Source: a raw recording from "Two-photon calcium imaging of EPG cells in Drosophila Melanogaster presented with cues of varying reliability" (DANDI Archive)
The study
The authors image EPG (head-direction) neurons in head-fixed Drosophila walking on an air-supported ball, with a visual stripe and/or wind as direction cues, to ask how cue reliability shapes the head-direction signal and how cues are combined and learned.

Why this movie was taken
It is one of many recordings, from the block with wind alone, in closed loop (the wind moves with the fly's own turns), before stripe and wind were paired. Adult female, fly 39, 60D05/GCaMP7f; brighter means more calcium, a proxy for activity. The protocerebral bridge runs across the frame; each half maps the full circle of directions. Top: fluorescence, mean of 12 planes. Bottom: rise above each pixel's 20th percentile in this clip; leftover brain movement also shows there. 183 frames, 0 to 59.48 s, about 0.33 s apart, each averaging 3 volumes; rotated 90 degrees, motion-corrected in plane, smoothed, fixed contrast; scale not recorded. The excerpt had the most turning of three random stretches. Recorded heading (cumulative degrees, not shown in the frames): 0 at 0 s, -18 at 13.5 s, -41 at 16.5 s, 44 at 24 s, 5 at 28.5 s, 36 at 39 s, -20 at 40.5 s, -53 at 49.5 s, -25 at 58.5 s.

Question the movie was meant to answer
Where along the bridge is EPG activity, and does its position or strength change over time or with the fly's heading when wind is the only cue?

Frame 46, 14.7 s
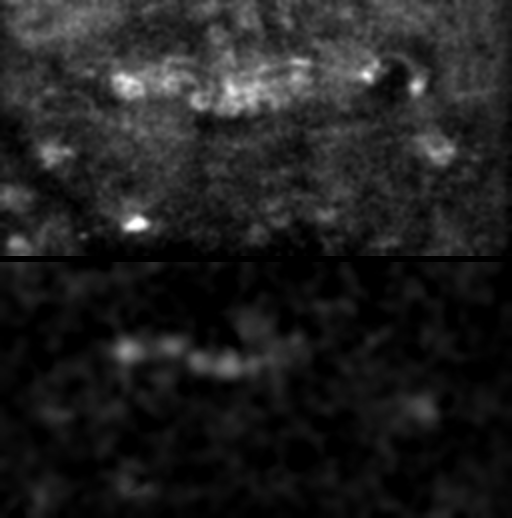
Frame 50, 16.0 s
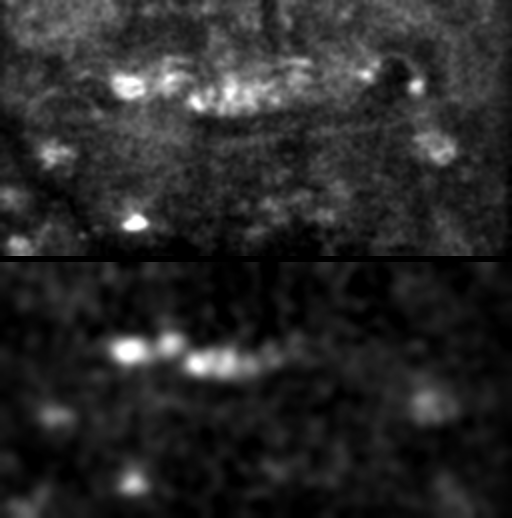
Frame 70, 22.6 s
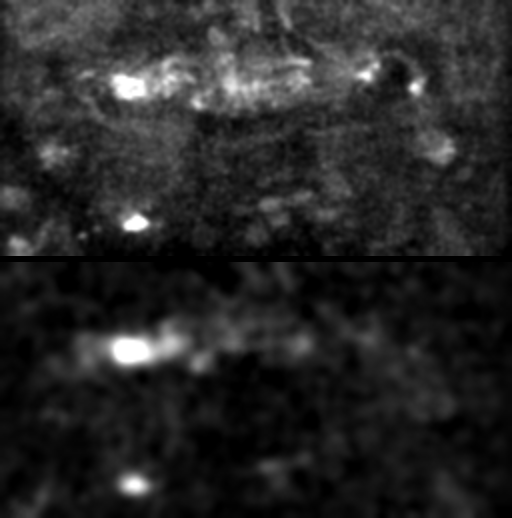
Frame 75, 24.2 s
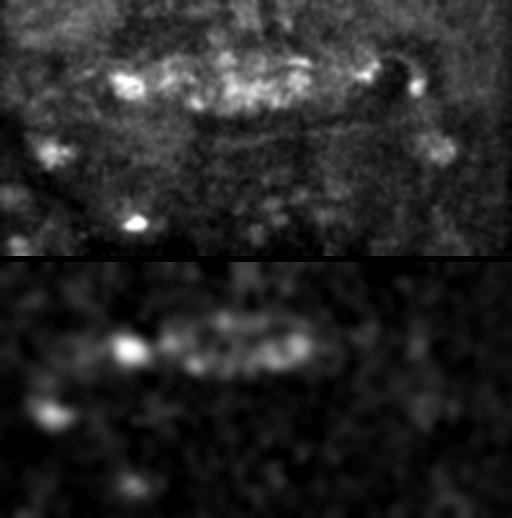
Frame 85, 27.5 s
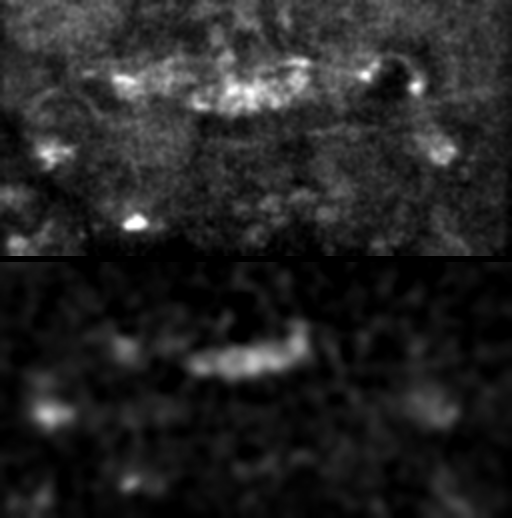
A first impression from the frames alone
The bump travels roughly once round the ring while the fly turns far less. Activity leaves the inner columns, concentrates in the outer patch by 22.6 s, and reaches the lateral end and the far half's inner column at 23.5 to 25.5 s. It then occupies the medial band and both lateral ends, with its peak moving across the midline by about 31 s. At 22.6 and 23.5 s a faint rise joins the outer patch toward the lateral end, supporting travel through the dim stretch rather than only a cross-fade. Listed heading stays between about -41 and 44 degrees and reverses after 24 s while the bump keeps going. A fixed-offset compass should not do this; high gain, drift, or offset remapping under wind are possible.

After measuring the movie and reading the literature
Fly's compass signal outran its recorded turning
In one stretch of one fly with only wind as a direction cue, the activity marking its sense of direction went almost once round its ring in 14 seconds while the recorded heading changed by only about 70 degrees; the cause was not tested.

What is missing comes first: full-rate yaw, wind-nozzle position, the rest of the block and a stripe-only block in this fly were not available, so the cause is untested. One statistical check also came out against the claim: shuffling column time courses gives net rotations as large by chance (p=0.20). A stricter test, requiring both bridge halves to rotate coherently, gave p=0.001 but was chosen afterwards.

EPG neurons are the fly's compass: a bump of activity on a ring, displayed twice along the protocerebral bridge, that should shift as much as the fly turns. In one episode in one fly, the bump moved about 351 deg between 17.0 and 31.1 s (339 and 361 deg from the two halves), while recorded heading rose by about 67 deg. A second tracker, with a continuity constraint, gave 320-360 deg. Columns peaked in order along the left and inner right bridge, and a mixture of starting and ending patterns explained nothing at 23.5-26.1 s, so this is travel. Residual motion was 0.3 px. Averaging 12 planes dims the outer right arm but is unlikely to produce such a sweep. The clip was picked for turning, so how often this happens is unknown.

A fixed-offset compass is excluded for this minute if the heading record is right. The first leg looks like overshoot (+192 for +76), but the second is +159 for -9. Without lag, no constant gain from -6 to 8 gives a stable offset; gain 3.7 does better only with an implausible 5 s lag. Yet bump and heading do covary (r 0.85 at 15-35 s, 0.42 at 40-58 s), which speaks against pure random drift.

Among five other movies, the same fly after pairing also over-rotated, with borderline unwrapping; the other wind flies (2) were too poorly tracked to count. Stripe fly 41 tracked near unity, so the method can find an accurate compass. Stripe fly 47 over-rotated relative to its record (-190 for -36), leaving room for under-reported yaw.

I judge weak anchoring with accumulating self-motion error most likely (50%), then under-reported turning (22%), true high gain (15%), remapping (8%) and phase artefact (5%).

The nearest paper opened is the source, which treats such instability as low encoding accuracy that varies between flies and says the bump drifts with the air off. Turner-Evans et al. describe drift and large shifts in darkness, and large bump movements during small turns with P-EN output blocked. What is left is one vivid example of a poorly anchored compass under wind, not a new phenomenon.

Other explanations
1) Recorded yaw under-reports the intended turning (FicTrac scale or axis, ball slip), about 22%. For: the bump over-rotates the right way in fly 39 and in stripe fly 47 (-131 for -39, -190 for -36). The method finds near-unity in stripe fly 41 (+246 for +220, +76 for +80, +108 for +115; best gain 1.1). Against: a scale error alone cannot give +159 for -9, nor +186 for +11 in fly 47.
2) Self-motion gain truly above 1, about 15%. For: the slopes above. Against: with no lag, the best gain from -6 to 8 is -1.8 (accuracy 0.42) and the best above 1 is 2.6 (0.33). Gain 3.7 reaches 0.69 only if the bump lags by 5 s, picked from many combinations and implausibly long; it also keeps open a timing mismatch between traces.
3) Offset remapping during wind learning, about 8%. It predicts a new stable offset; none is seen in this clip.
4) Phase artefact from dim glomeruli, cross-fade, plane averaging or motion, about 5%. Against: two trackers and both halves agree, order is sequential. For: failed shuffle null.
Heading aliasing is unlikely here: bump speed in the window is median 25, maximum 72 deg/s, under 180 deg per 1.5 s.

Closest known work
PMC12321575 (opened): nearest; same data set, unstable offsets quantified as low encoding accuracy. Left over here: one described episode of nearly one revolution for about 70 deg of heading.
PMC5440168 (opened, passages): in darkness EPG activity tracks turns with drift and 'larger, low frequency shifts'; with P-EN output blocked the bump 'makes large movements across the ellipsoid body even during small turns'. Same kind of mismatch; differs in darkness or blocked neurons rather than wind and intact flies.
PMC9286743 (opened, passages): model; cites fly PVA-heading correlation in darkness of 0.3-0.95. No wind.
PMC7507644, PMC4704792, PMC6320684: tried, not in the open collection, so not read.
PMC10060160: not opened, search hit on drift in head-direction cells.

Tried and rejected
Cross-fade between two fixed patterns: rejected. Residual in-plane motion or background change: rejected. One constant gain without lag, -6 to 8: not supported. Bin-pair time-shuffle null on net travel: not significant, p=0.20; a stricter, later-chosen test passed. Left-right time-shift coherence: uninformative. First regression on 1.5 s differences: too noisy, with unwrapping failures in flies 38, 40 and 39 after pairing. Eight literature searches gave no report of over-rotation under wind.

